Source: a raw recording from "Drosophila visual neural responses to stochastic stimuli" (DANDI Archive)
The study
The authors altered ion channel expression in single cell types of the fly's motion-detection circuit and asked how input timing relates to the speed tuning of the direction-selective cells T4 and T5. Tm3 is an excitatory medulla input to T4.

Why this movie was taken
It is one of many recordings collected to measure visual responses in control and manipulated flies; it was not chosen for what it shows and may be uneventful. A living female Drosophila carries RNAi against the potassium channel slowpoke in Tm3 (Tm3_ArcLD_SloRNAi). One grey panel shows two-photon fluorescence (930 nm) of the voltage indicator ArcLight in Tm3 neurons of the optic lobe; it dims slightly on depolarisation, perhaps too little to see. Visual stimuli were used, but what was shown during this clip is not stored. The clip has 195 frames, 0 to 59.69 s, each averaging 4 raw frames (about 0.31 s), assuming 13 Hz; the series header says 3 Hz, taken as an error. Stored frames appear already motion-corrected, so black margins or jumps may occur. Smoothing is 1 px, contrast fixed, bleaching uncorrected, scale unknown; orientation may be rotated or mirrored. Horizontal stripes or uniform flicker are probably stray stimulus light.

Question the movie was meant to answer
How does the voltage signal of Tm3 neurons behave over time during visual stimulation when slowpoke is targeted by RNAi?

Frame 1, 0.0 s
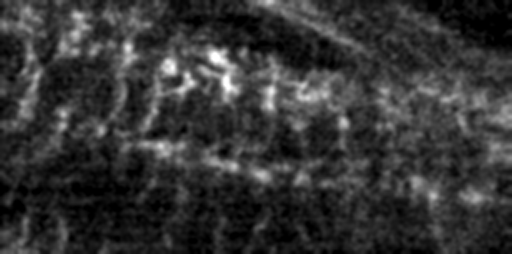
The cells here are Tm3 neurons, columnar cells repeated across the fly's optic lobe. In other work, each Tm3 gathers input mainly from the lamina neuron L1 in the outer medulla. L1's glutamate is inhibitory, so when light increases and L1 hyperpolarises, Tm3 is released and depolarises, briefly and fast. That sign change is shared between routes: GABA inhibition also contributes, and removing the glutamate-gated channel from the medulla cell alone does not abolish ON responses [PMC6845231]. Its axon carries this ON signal to medulla layers 9 and 10, where acetylcholine excites T4 dendrites, and then on to the lobula. Slowpoke is a calcium-activated potassium channel that helps repolarise membranes, so knocking it down could prolong or reshape Tm3 responses and shift the input timing that T4 uses. How completely the RNAi removed the channel cannot be judged here.

The Tm3 arbors appear intact: several roughly parallel neurites carry side branches and swellings, and a band of varicosities crosses the columns beneath them, with faint processes continuing beyond. The band is probably the layer 9–10 terminals and the fainter processes axons heading for the lobula, although the layers are not marked. ArcLight is uneven between cells, which mostly reflects indicator level and how much membrane lies in focus. One frame therefore gives a baseline, not a voltage; depolarisation would appear as slight dimming of the same neurites later.

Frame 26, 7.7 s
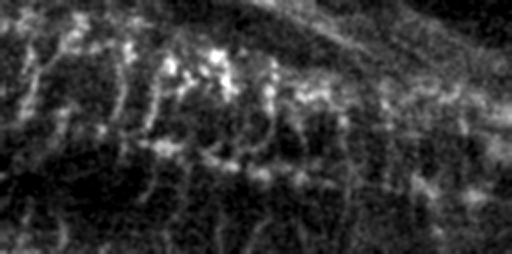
The Tm3 neurons show no voltage change that can be read by eye over these 7.7 s. The swellings in the upper arbors and along the lower band keep nearly the same relative brightness, with no dimming that spreads or persists beyond frame-to-frame flicker. This does not show that the cells were silent. In other work Tm3 responses are brief, so averaging over about 0.31 s would shrink an already small ArcLight dip, and columns seeing different parts of a stimulus need not respond together. Nor does it tell us what slowpoke knockdown does.

The stray light does say something about what the fly was seeing. Fine striping lasts until about 5 s, then gives way to slower, broader brightness swings at the same average level. The light flicker became slower rather than disappearing, so this is probably the boundary between two stimulus epochs, and a Tm3 response might be sought there.

The anatomy is clearer too. Averaged over the interval, a thin neurite descends from a central upper arbor and turns sideways just above the lower band, while finer processes continue below the band. Single frames hide stretches of it because it is thin and dim against the noise; its appearance at 7.7 s is neither growth nor a voltage change.

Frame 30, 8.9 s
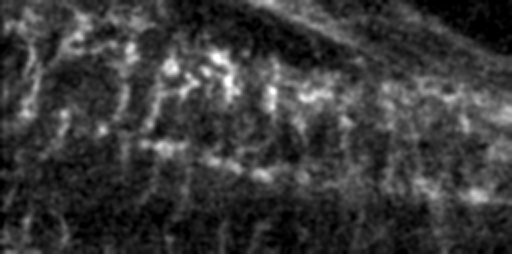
The Tm3 neurons again show no readable voltage response in this 1.2 s. The thin neurite leaving a central upper arbor seems to weaken after 7.7 s, while the thick swellings just above it stay bright, but this is a change in how well it can be seen. The background around the arbors swings upward at 8.0 s and again at 8.6 s, as the slow stray light brightens, and that hides thin processes first. The rest of the flicker is no larger than in other tissue of the same brightness.

Depolarisation is an unlikely cause. ArcLight changes by roughly 30–40% for a full 100 mV step in cultured cells [PMC3842285], so a modest graded response should move it by only a few percent, far too little to hide a neurite; in a small neuron like Tm3 it would probably spread to the neighbouring swellings too. The neurite still shows, with its sideways turn, when these frames are averaged. Any slowpoke-dependent change in Tm3 repolarisation would therefore have to be sought in the brighter swellings and terminals, averaged over many stimulus repeats.

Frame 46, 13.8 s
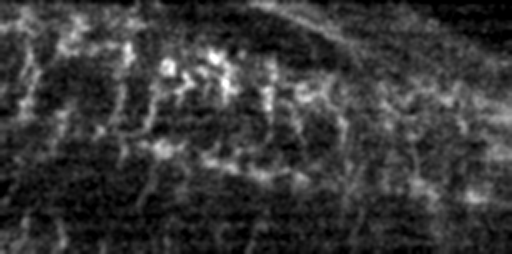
The Tm3 neurons still show no voltage change that can be read by eye, and the columnar wiring is the same throughout. Averaged over the interval, fine neurites run below several neighbouring upper arbors at once: the central one that turns sideways above the terminals, and a curved one in the next column that descends toward the deeper band. This supports each column having its own link between upper arbor and terminals, although not every process can be traced end to end.

The bright upper swellings hold nearly steady. One terminal varicosity in the central band looks brighter at 8.9 and 12.9 s and weaker at 10.5–11.4 and 13.8 s, but these steps of under 10% are about the size of its ordinary frame-to-frame noise, so they show neither depolarisation nor movement. Single terminals are too noisy here for a slowpoke-dependent change to be read from individual frames.

Fine striping returns at about 10 s, some 5 s after it stopped. The return suggests the stimulus alternates between epochs, which would give Tm3 repeated transitions to respond to.

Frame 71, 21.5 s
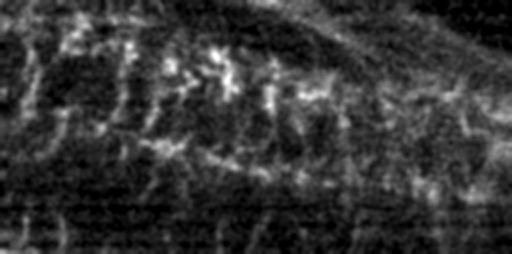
The Tm3 neurons still give no voltage change that can be read by eye, but averaging the interval shows more of how one cell may be wired. The neurite below the rounded upper swelling continues upward beside that swelling and also sends a bridge to the neighbouring Y-shaped branch. Single frames favour one route or the other, but the bridge has similar strength from 15.1 to 21.5 s. Both may belong to one arbor, or processes may overlap in depth. A second thin process hangs from the base of the Y-shaped branch. Fine processes leave the bright terminal cluster and run deeper, consistent with axons heading for the lobula.

The rounded swelling is about 5% weaker at 21.5 s, which is no more than its usual frame-to-frame scatter, so it is not evidence of depolarisation. Striping stops at about 15 s and returns at 20 s, keeping the rhythm of roughly 5 s with and 5 s without. That is probably the alternation of two stimulus conditions and offers a way to group Tm3 signals even though the stimulus record is missing. Stray light adds to the image, so it must be removed before any small ArcLight change is read.

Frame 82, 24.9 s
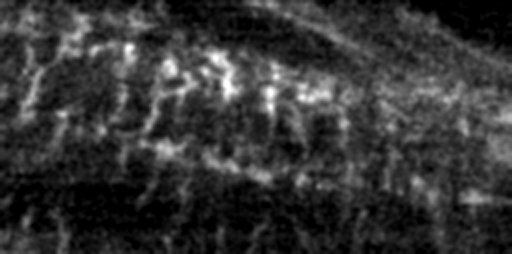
The Tm3 neurons still give no response readable by eye, but grouping the signal by the striping suggests one. The bright upper swelling of the central column averages about 5% dimmer in the three striped epochs so far than in the two unstriped ones between them. ArcLight dims on depolarisation, so this could mean more depolarised Tm3 cells during striping; a small stimulus-linked tilt or movement of the brain could do the same.

The branching of the upper arbors is also clearer. The neurite beneath the rounded swelling joins the neighbouring Y-shaped branch, most plainly at 24.9 s, supporting the one-arbor reading, though overlap in depth remains possible. Near the edge of the field, an oblique process connects another neurite to the adjacent bright arbor, while a rising process runs beside that neurite. Such sideways branches fit other work in which a Tm3 receives L1 input from several neighbouring columns, unlike Mi1, another T4 input, which samples one [PMC4496578].

The rounded swelling's apparent recovery at 22.2 s lies within its frame-to-frame scatter, so it reveals nothing about slowpoke.

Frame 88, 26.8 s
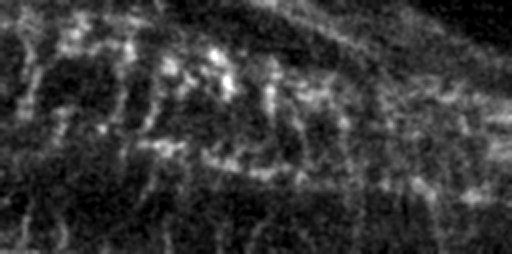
The Tm3 neurons show no readable voltage response in this interval, and their wiring stays as it was. The bridge from the neurite beneath the rounded swelling to the Y-shaped branch looks weaker at 25.5 and 25.8 s and stronger at 26.5 s, but changes of that size are common in dim processes here, and averaging these frames shows the bridge present. The thin sideways process at the neurite's lower end, just above the terminals, is clear at 24.9 and 25.2 s and does not recover with the bridge at 26.5 s, so the two are not visibly moving in and out together. The thicker terminal cluster below stays bright throughout.

The sideways process reaches toward a short descending fibre in the neighbouring column, so this neurite may not feed the terminal cluster directly beneath it, although overlap could mislead. In that column, another neurite reaches a small varicosity at 25.8 s, probably a terminal of its own.

Striping ends at about 25 s, on the same 5 s rhythm as before; no abrupt dimming or brightening of the Tm3 arbors can be seen at this single transition.

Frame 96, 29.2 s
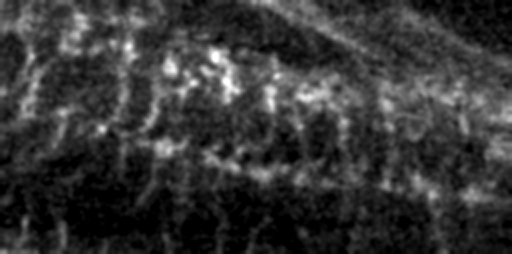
The Tm3 neurons still show no readable voltage response: the bright upper swellings and main terminal clusters keep similar brightness. The wiring near the edge of the field is clearer. An oblique process connects the lower neurite to the adjacent bright arbor at nearly constant strength from 27.1 to 29.2 s, supporting a sideways branch that could carry input from a neighbouring column.

A second, rising process approaches the same place but runs beside the lower neurite with a narrow dark gap between them. It is therefore more likely a neighbouring Tm3 process overlapping this column than the other arm of a fork, although a hidden junction at another depth cannot be excluded.

In the next column, the curved neurite reaches the small varicosity at 28.0 s, as it did at 25.8 s, and the link shows again when these frames are averaged, suggesting a real connection. Its apparent losses in single frames are what noise does to so thin a process, and nothing here reports on slowpoke.

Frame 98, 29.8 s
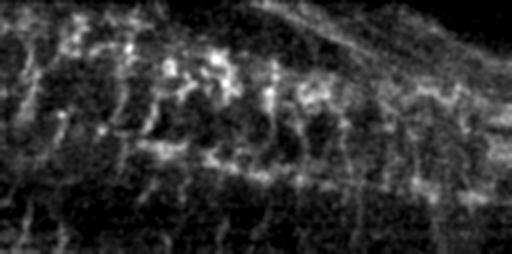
The Tm3 neurons still show no readable voltage response, but a long stretch of wiring can be followed. In a column beyond the central arbors, a thin fibre descends from the upper arbor and crosses the terminal band at 29.8 s, and another stretch continues below it. The lower stretch lies slightly to one side and was already visible at 29.5 s, so it could be the same axon shifting course or a neighbouring one. Either way, it supports Tm3 cells carrying their signal past the T4 input layers toward the lobula, though the lobula itself is not identified. In the column between, another thin fibre reaches a terminal varicosity from above.

The terminal cluster beneath the rounded swelling keeps the same sideways arm in these frames. The arm seems to reach farther toward the descending neurite at 29.8 s, but the brightening is close to the noise, so whether this neurite feeds that cluster stays open. Nothing here needs a change in terminal shape or voltage.

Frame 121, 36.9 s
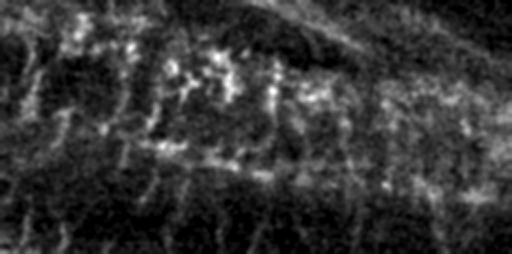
The Tm3 neurons still give no readable voltage response. The main upper swellings and terminal clusters stay bright over these 7 s, although brief responses could be missed.

The column beside the rounded swelling gains the firmest link so far: its curved neurite runs from the upper arbor into the small varicosity at 31.1 s, and again from 33.2 to 36.9 s, so they are probably one cell. The link between the neighbouring neurite and the Y-shaped branch is weak at 33.2 s but visible at 31.1, 33.8, 35.7 and 36.9 s, so it was not lost for seconds. It is, however, dimmer on average than in the first 10 s, while the small varicosity has brightened. Opposite slow trends in neighbouring processes suggest the tissue is drifting gradually in depth.

The central curved neurite again turns sideways above the terminals, and fine fibres lie below several columns. This fits Tm3 axons carrying parallel, column-by-column signals toward the lobula. Striping runs from about 30 to 35 s and then stops, so the darker background at 36.9 s is not evidence of depolarisation or of a slowpoke effect.

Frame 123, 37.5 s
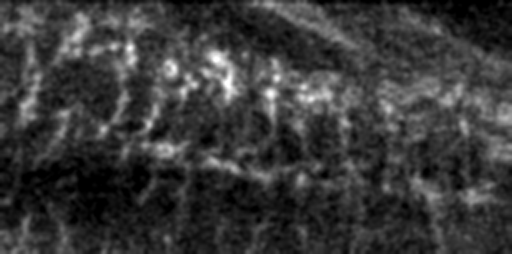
The Tm3 neurons show no readable voltage response over this 0.6 s, and their arbors do not visibly change. In the column beside the rounded swelling, the neurite stays linked, or nearly so, to its small varicosity in all three frames, again favouring one cell.

The central curved neurite looks less complete after 36.9 s, and a terminal varicosity near it dims at 37.2 and 37.5 s. Depolarisation would dim ArcLight too, but two noisy frames cannot show it: the neurite's loss is no larger than its usual scatter, its bend is still there when the three frames are averaged, and the varicosity's dip of about 20% at 37.5 s is far larger than a plausible graded response.

The rounded swelling looks ring-like at 37.5 s, possibly because ArcLight sits in the membrane around unlabelled cytoplasm, although noise or looping branches could mimic this. None of this reports on slowpoke.

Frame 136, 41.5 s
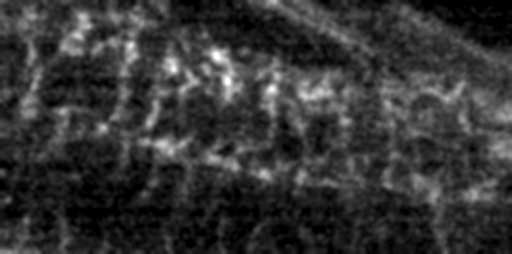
The Tm3 neurons still show no readable voltage response: the upper swellings and terminal clusters stay bright, even as striping returns at about 40 s. If that marks a new stimulus epoch, any accompanying response was too small, brief or local to see at this single transition.

The terminal cluster beneath the rounded swelling shows a darker centre repeatedly from 37.5 to 40.3 s, clear at 38.8 s and less so by 41.5 s. It remains when these frames are averaged, so it is not noise; ArcLight in the membrane around unlabelled cytoplasm, or closely packed terminal branches, could produce it. The rounded swelling looks filled at 38.8 s, so it gives weaker evidence for such a membrane outline.

The neurite below that swelling shows a faint bridge to the Y-shaped branch at 40.9 s, again favouring one arbor, and a second thin process descends from the base of that branch. Thin processes also link varicosities along the terminal band, probably neighbouring terminals touching or overlapping where T4 dendrites would receive them. None of this reports on slowpoke.

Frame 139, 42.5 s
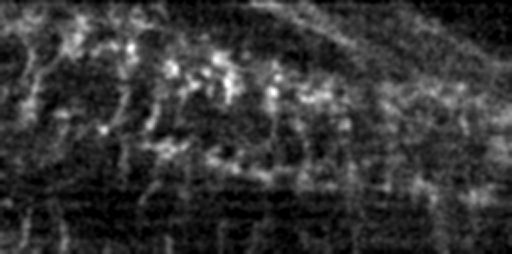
The Tm3 neurons still show no readable voltage response over this second: the upper swellings and terminal clusters keep their brightness, and the same thin branches are present throughout.

A thin process descends from the base of the Y-shaped branch and runs beside the neurite below the rounded swelling rather than into it, while a faint bridge still joins the two above. One Tm3 may therefore send down two processes, or the branch may belong to a second Tm3 whose process overlaps the first.

The central curved neurite looks stronger at 42.2 s than at 41.8 or 42.5 s, but its route, including the sideways turn, shows when the three frames are averaged. Changes within a third of a second are at the level of noise for such a thin process. Near the edge of the field, the oblique process still reaches the adjacent arbor, supporting a sideways branch. None of this reports on slowpoke.

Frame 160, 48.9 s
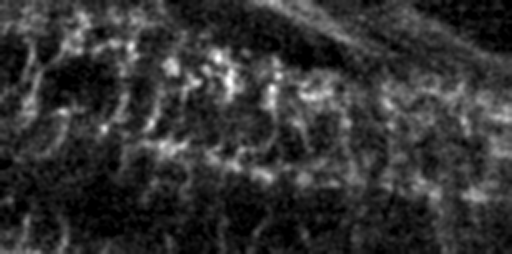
The Tm3 neurons still show no readable voltage response by eye: the upper swellings and terminals stay bright while striping ends at about 45 s. A central upper swelling looks weaker at 46.8 s, but by no more than its usual frame-to-frame scatter, so this is not a sign of depolarisation.

Slow change is clearer than fast change. The rounded swelling, the Y-shaped branch and the brightest upper arbor are now more than 10% dimmer than in the first 10 s, while the small varicosity beside them is about 20% brighter. Neighbouring parts moving in opposite directions point to slow drift in depth, with bleaching probably contributing, rather than a sustained voltage change.

Near the edge of the field, the oblique process to the adjacent arbor is faint at 43.7 s and plain at 48.9 s, and averaging shows it linking throughout. The rising process runs beside the lower neurite. Such a sideways link would let one Tm3 collect L1 input from neighbouring columns.

Between that neurite and the next column, a small varicosity gives off a curved fibre, seen at 43.7, 45.5 and 48.9 s, probably an axon or terminal branch. None of this reports on slowpoke.

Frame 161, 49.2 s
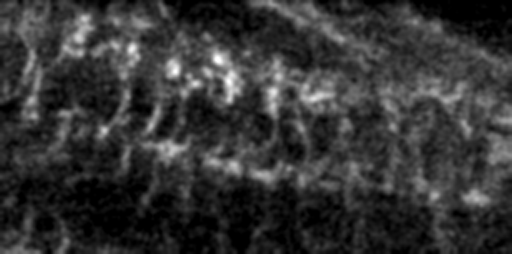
The Tm3 neurons show no readable voltage response in this single step of 0.3 s, and no change in wiring can be established. Near the edge of the field, the oblique process to the adjacent arbor is dimmer than at 48.9 s, but it keeps about its average brightness, so its link to the lower neurite need not have been lost. The rising process again runs down beside that neurite with a dark gap between them, favouring a separate overlapping process.

The small varicosity on the curved fibre looks flatter and dimmer than a frame earlier. Averaging the two frames still shows the same varicosity with a short side arm, and one noisy frame cannot distinguish a change of shape from chance. In the next column, the neurite runs unbroken into its own varicosity, with a short side twig just above, again favouring one cell. None of this reports on slowpoke.

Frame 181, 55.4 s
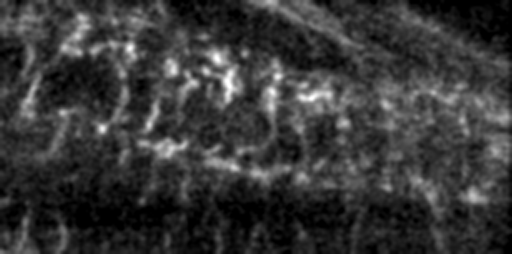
The Tm3 neurons still show no readable voltage response by eye: the upper swellings and main terminals stay bright through a full striped epoch, from about 50 to 55 s.

The central curved neurite now shows its route best. It leaves its upper arbor, descends, then turns sideways and runs just above the terminal band, plainly at 50.2, 52.3 and 55.4 s. At 54.5 s the turn is harder to follow in the single frame, but its overall brightness is ordinary. Its end reaches a bright spot and a small oblique twig just above the main band, with a dark gap below. It may join terminals out of plane, end in that spot, or send a side branch there while its main axon continues elsewhere.

Near the edge of the field, the oblique link to the adjacent arbor is visible while the rising process runs separately, again favouring overlap over a fork. Fine fibres beyond the terminals in several columns are consistent with lobula-bound axons. None of this reports on slowpoke.

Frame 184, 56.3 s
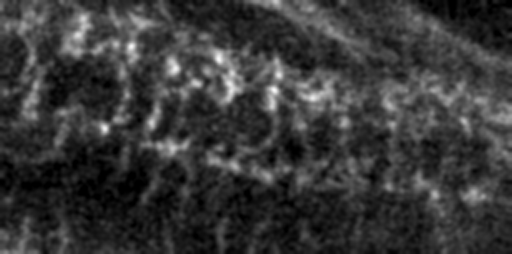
The Tm3 neurons still show no readable voltage response, but one cell's likely full route can be followed. At 56.0 s, in a column beyond the centre, a thin fibre runs from the upper arbor through the terminal band and on below it; averaging the neighbouring frames shows the same course. Like the fibre at 29.8 s, which lies in the same column, it supports a Tm3 passing the T4 input layers on its way, probably, to the lobula.

Beneath the rounded swelling, the neurite's lower end lies close to the side arm of the terminal cluster, with faint signal between them. The slight strengthening by 56.3 s is within noise, so the connection is possible rather than shown. Below that cluster, an oblique fibre points back toward it, perhaps its onward axon. The cluster's dark centre is present at 55.7 and 56.0 s. The central neurite's sideways turn is weaker at 55.7 s and stronger at 56.0 s, again within the scatter of so thin a process and not a sign of depolarisation. None of this reports on slowpoke.

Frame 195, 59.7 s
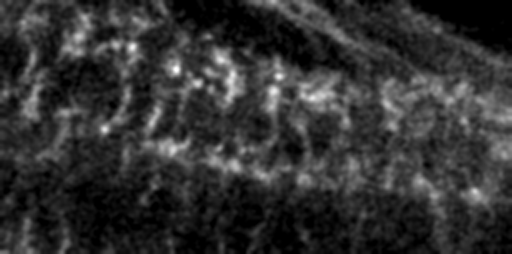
The Tm3 neurons end the clip with the same wiring but not the same brightness. Compared with the first 10 s, the rounded swelling, the Y-shaped branch and the brightest upper arbor are about 15–22% dimmer, while the small varicosity is about 30% brighter and a neighbouring neurite 10% brighter. Such opposite trends fit slow drift in depth plus some bleaching, not one sustained voltage change.

A faster change follows the striping. Across six striped and six unstriped epochs, the central upper swelling is about 4–5% dimmer whenever striping is present, and central and farther columns about 2% dimmer on average, while columns nearer the rounded swelling hardly change. That size and direction could be ArcLight reporting greater depolarisation in some Tm3 columns. The obliquely running tract outside the arbors dims too, so a small stimulus-linked movement or tilt is also possible.

Beneath the rounded swelling, the bridge to the Y-shaped branch is faint but visible at 57.5 and 59.7 s beside a second descending process, so one Tm3 with two processes remains plausible. Just beyond the central neurite, a curved fibre descends toward a terminal varicosity, probably another column's link to the T4 input layers. Testing slowpoke's role would need stimulus-aligned averages at finer time resolution, focus checks and control flies.

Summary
In other work, Tm3 neurons are released from L1-driven inhibition when light increases, depolarise briefly, and excite T4 dendrites in medulla layers 9–10 before their axons continue to the lobula. Slowpoke, a calcium-activated potassium channel, should help end such depolarisations. Here the Tm3 arbors, labelled by ArcLight, kept their columnar layout from 0 to 59.7 s: upper swellings, descending neurites and a deeper varicose band, probably the T4 input layers. Stray light followed a regular rhythm of about 5 s of fine striping and 5 s of slower brightness swings, probably two alternating stimulus conditions. No response could be read by eye, but the central upper swelling averaged about 4–5% dimmer in striped epochs than in unstriped ones, all six times. Over the minute, several upper swellings dimmed by 15–22% while a nearby varicosity brightened by about 30%, which fits slow drift in depth plus bleaching. Thin neurites seemed to come and go between frames, but no more than noise and stray light would produce; averaged frames show the same wiring throughout.

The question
This movie answers the question only in part. There is no large, shared voltage change. A small dimming of central and farther columns follows the striped epochs, in the direction ArcLight would report depolarisation, while nearer columns hardly change. It repeats too regularly to be chance, but a tract outside the arbors dims as well, so stimulus-linked tilt or movement could also cause it. Three other slowpoke-RNAi flies with the same light rhythm did not share a consistent change in their brightest structures. Averaging over about 0.31 s would blunt fast depolarisations. The stimulus itself is unknown, and no matched control response was available, so nothing can be said about slowpoke.

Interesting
The epoch-linked dimming in the central column is the best candidate for a Tm3 voltage signal. I am fairly sure of the dimming, but not that it is voltage. Aligning raw frames to the stimulus record, beside a voltage-insensitive marker in the same cells, would test this.

An oblique process links a neurite near the edge of the field to the adjacent bright arbor throughout the clip, while a rising process beside it stays separate. It could let one Tm3 pool L1 input across columns. I am confident of the process, less sure it belongs to one cell. Single-cell labelling with a z-stack would test this.

The central curved neurite turns sideways just above the terminal band (plain at 50.2, 52.3 and 55.4 s; present in averages from the start). Its terminals may sit beside its upper arbor's column, or this may be a side branch. I am confident of the turn, not its target. Tracing sparsely labelled cells, or comparing connectome reconstructions, would show where it ends.

The terminal cluster beneath the rounded swelling has a dark centre that is present for most of the clip and becomes clearer as the tissue drifts. It could be a bouton with membrane ArcLight around unlabelled cytoplasm, or several packed branches. My confidence in either is low. Adding a cytoplasmic marker at higher resolution would distinguish them.

